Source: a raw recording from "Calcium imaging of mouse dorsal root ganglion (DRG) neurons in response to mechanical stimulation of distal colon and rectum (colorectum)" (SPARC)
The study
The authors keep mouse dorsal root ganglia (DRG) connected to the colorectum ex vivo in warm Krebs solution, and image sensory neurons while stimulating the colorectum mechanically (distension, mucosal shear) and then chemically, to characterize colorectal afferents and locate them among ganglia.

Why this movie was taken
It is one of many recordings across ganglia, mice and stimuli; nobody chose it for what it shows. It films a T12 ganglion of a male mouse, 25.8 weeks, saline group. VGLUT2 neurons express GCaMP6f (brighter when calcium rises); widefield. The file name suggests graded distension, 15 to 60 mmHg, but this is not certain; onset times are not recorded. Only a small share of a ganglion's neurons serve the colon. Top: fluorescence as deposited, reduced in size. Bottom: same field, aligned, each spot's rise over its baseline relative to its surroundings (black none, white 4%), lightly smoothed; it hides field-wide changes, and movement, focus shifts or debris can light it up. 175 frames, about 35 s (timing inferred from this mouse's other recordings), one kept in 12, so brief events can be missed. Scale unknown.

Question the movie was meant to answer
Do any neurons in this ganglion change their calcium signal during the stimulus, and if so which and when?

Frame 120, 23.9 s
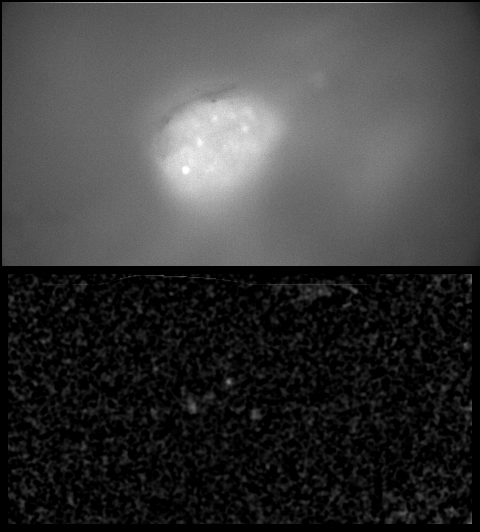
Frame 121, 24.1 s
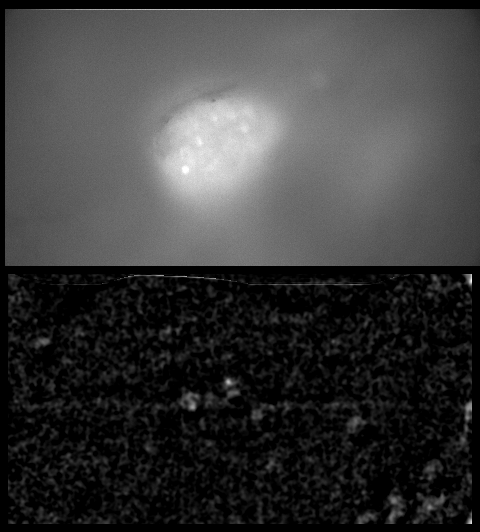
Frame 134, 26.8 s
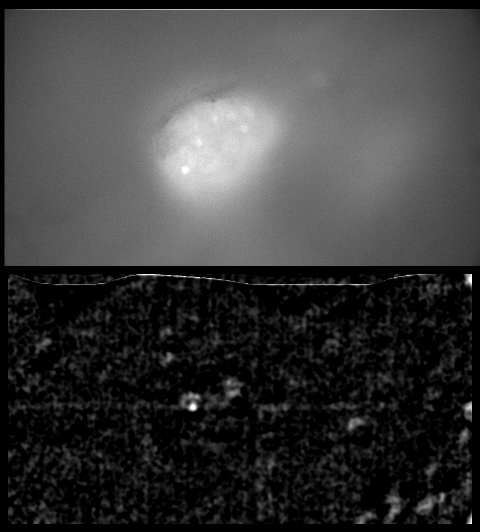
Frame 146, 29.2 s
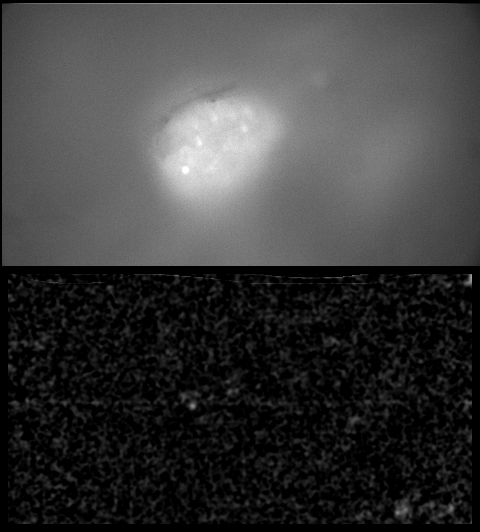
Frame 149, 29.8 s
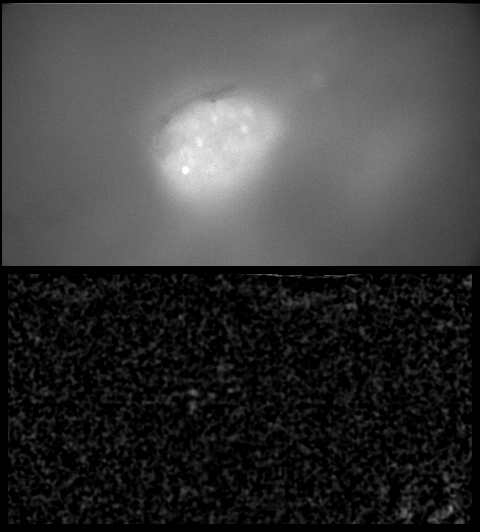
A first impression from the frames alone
One neuron holds raised calcium only during the largest of four graded pulls. Seen: this spot is flat at 11.1 and 17.9 s, during smaller pulls. It starts near 23.7 s, reaches about 4% by 24.9 s, holds to 28.0 s, and leaves a fading tail after the release at 29.2 s. The neighbouring ring mark keeps its shape while the spot climbs. Known: summed GCaMP6f transients give a plateau during sustained firing, and splanchnic afferents with high distension thresholds exist. Inference: it could be a high-threshold, slowly adapting colonic afferent. There was a single trial and the cell also rises at 31.8 s without a pull, so a spontaneous burst remains possible.

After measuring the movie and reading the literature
Neuron lit at strongest stretch also fires unprompted
One sensory nerve cell truly brightens during the strongest of four apparent gut stretches and not the weaker three, but this was seen once, the timing does not match the movement exactly, and the cell also brightens without any stretch, so it cannot yet be called a strong-stretch sensor.

What cannot be tested comes first. The strongest step was given once, no pressure log exists, the cell was not traced to the colon, and no other movie repeats distension in this focal plane. Cause, threshold and target are therefore untested.

What is seen is one cell, in one of four steps. The ganglion moves in four growing displacements of about 5 s, fitting the paper's 15, 30, 45 and 60 mmHg protocol. The cell averages 0.16, 0.17, 0.10 and 3.88% in these steps.

It lies among dust rings and beside a bright soma. I fitted tissue and camera patterns separately and removed both: the rings vanished, the spot stayed above 4%. The soma profile shows no matching loss. The unsmoothed upper panel also shows the rise, so smoothing or thinning of frames did not produce it; widefield light from another depth remains possible.

The timing argues both ways. The rise starts at frame 118.2, about half a second before the ganglion jumps, and the decline at 140.0, about a second before release. A second cell starts at the same moment (z=4.2). Shifting the trace in time, overlap with step 4 has p=0.011, but p=0.063 if any step would have counted. It is one event, so these values are weak.

The same spot is active three times outside distension steps: a small rise at 158-164 here, and in the shear movie at frames 1-7 and 154-175, the last peaking at 5.6%. That is higher than the 4.6% in step 4. Yet it stays above 3% for 13 frames against 21, and no 25-frame window of that movie reaches the step-4 mean (3.45 against 3.88%). The recording ends during this burst, so its length is a lower bound. The reader's own refutation condition, equally long bursts without distension, is thus only partly met. The late burst may be an after-effect of shear, but the cell was already raised at frame 1. In the other plane the site is flat (0.40%), probably because the cell is out of focus; I do not count it either way.

High-threshold colonic afferents are known in this preparation (PMC7991386, PMC6513768) and in splanchnic nerve (PMC6288476), and gut afferents discharge spontaneously (PMC4983623). Nearest is PMC7991386, whose text I found silent on spontaneous firing; its traces I could not see. What is left as new is one cell. I put a true response at 45%, a coinciding unprompted burst at 45%.

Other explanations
1) Moving dust or sensor row. FOR: a dust ring and midline touch A. AGAINST: survives dust subtraction; seen in Lyr2_3 after movement ended. About 2%.
2) Shift or defocus of the soma beside it. FOR: fitted soma centre moves ~0.5 px in step 4. AGAINST: no matching loss, slow kinetics, rise at 158-164 with stable position. About 3%.
3) High-threshold muscular afferent as the source defines it, without ongoing activity. FOR: no response at the lowest step. AGAINST: 3 episodes outside distension; no response at steps 2-3. Under 10%, inside the 45% for drive.
4) Something earlier than the visible movement (valve, pressure rise, contraction). FOR: A and B both lead by ~0.5 s, ~0.3 px creep. AGAINST: no log. Not separable from drive.
5) After-effect of shear explains the late Lyr2_3 burst. FOR: follows the shear movement. AGAINST: ~4 s later, and already active at frame 1. About 15%; if true, only 2 of 3 outside episodes, both weaker or partial, count as unprompted.

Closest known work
NEAREST, PMC7991386, opened: same preparation, 5-s steps, T12 included, high-threshold class. Left as new: only a single cell responding at the last step alone, with activity outside distension.
PMC6513768, opened: 791 lumbosacral neurons, 18.2% of L6 cells high-threshold; GCaMP6f sums above 0.5 Hz and recovers in 1-2 s, fitting the plateau and decay. Differs: lumbosacral only; no text on spontaneous firing found.
PMC6288476, opened passages (review): serosal/vascular (>40 mmHg) and mesenteric splanchnic afferents; mesenteric ones often rapidly adapting. Differs: mainly nerve recordings.
PMC4983623, opened passages: spontaneous discharge and high-threshold fibres in mouse gut nerve; whole-nerve and single-unit, ageing study.
PMC5117853, opened passages: GCaMP3 skin neurons, not close.
PMC3025511: not in the open collection. PMC12401814, PMC6529466, PMC6625980: search results only, not opened.

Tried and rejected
Rejected: dust/sensor artefact, soma shift. The first pass on the shear movie gave false peaks from alignment jumps; repeated after residual registration. Blobs in Lyr1_2 at its strongest step look like shifted dust, not a repeat. Cell B's bump in Lyr1_3 near frame 26 sits at a movement onset, not used. The two planes being one trial: lag correlation at A 0.05 at 10 frames, uninformative, since defocus would also hide it; higher values at B and the bright soma may be movement.
CORRECTED from my first version: the unprompted burst is not equally long. Above 3% it lasts 13 frames vs 21, so the reader's refutation condition is only partly met; I lowered coincidence from 50 to 45%.
PROCESSING: could averaging or excerpting make it? The lower panel's smoothing mixes frames, but the unsmoothed top panel shows it at 5-6%. Keeping 1 frame in 12 cannot make a 25-frame plateau, but can hide spikes and blurs onset by about 0.2 s. Widefield projection can put light from a deeper cell at this spot, so its depth and one-cell identity are inferred.

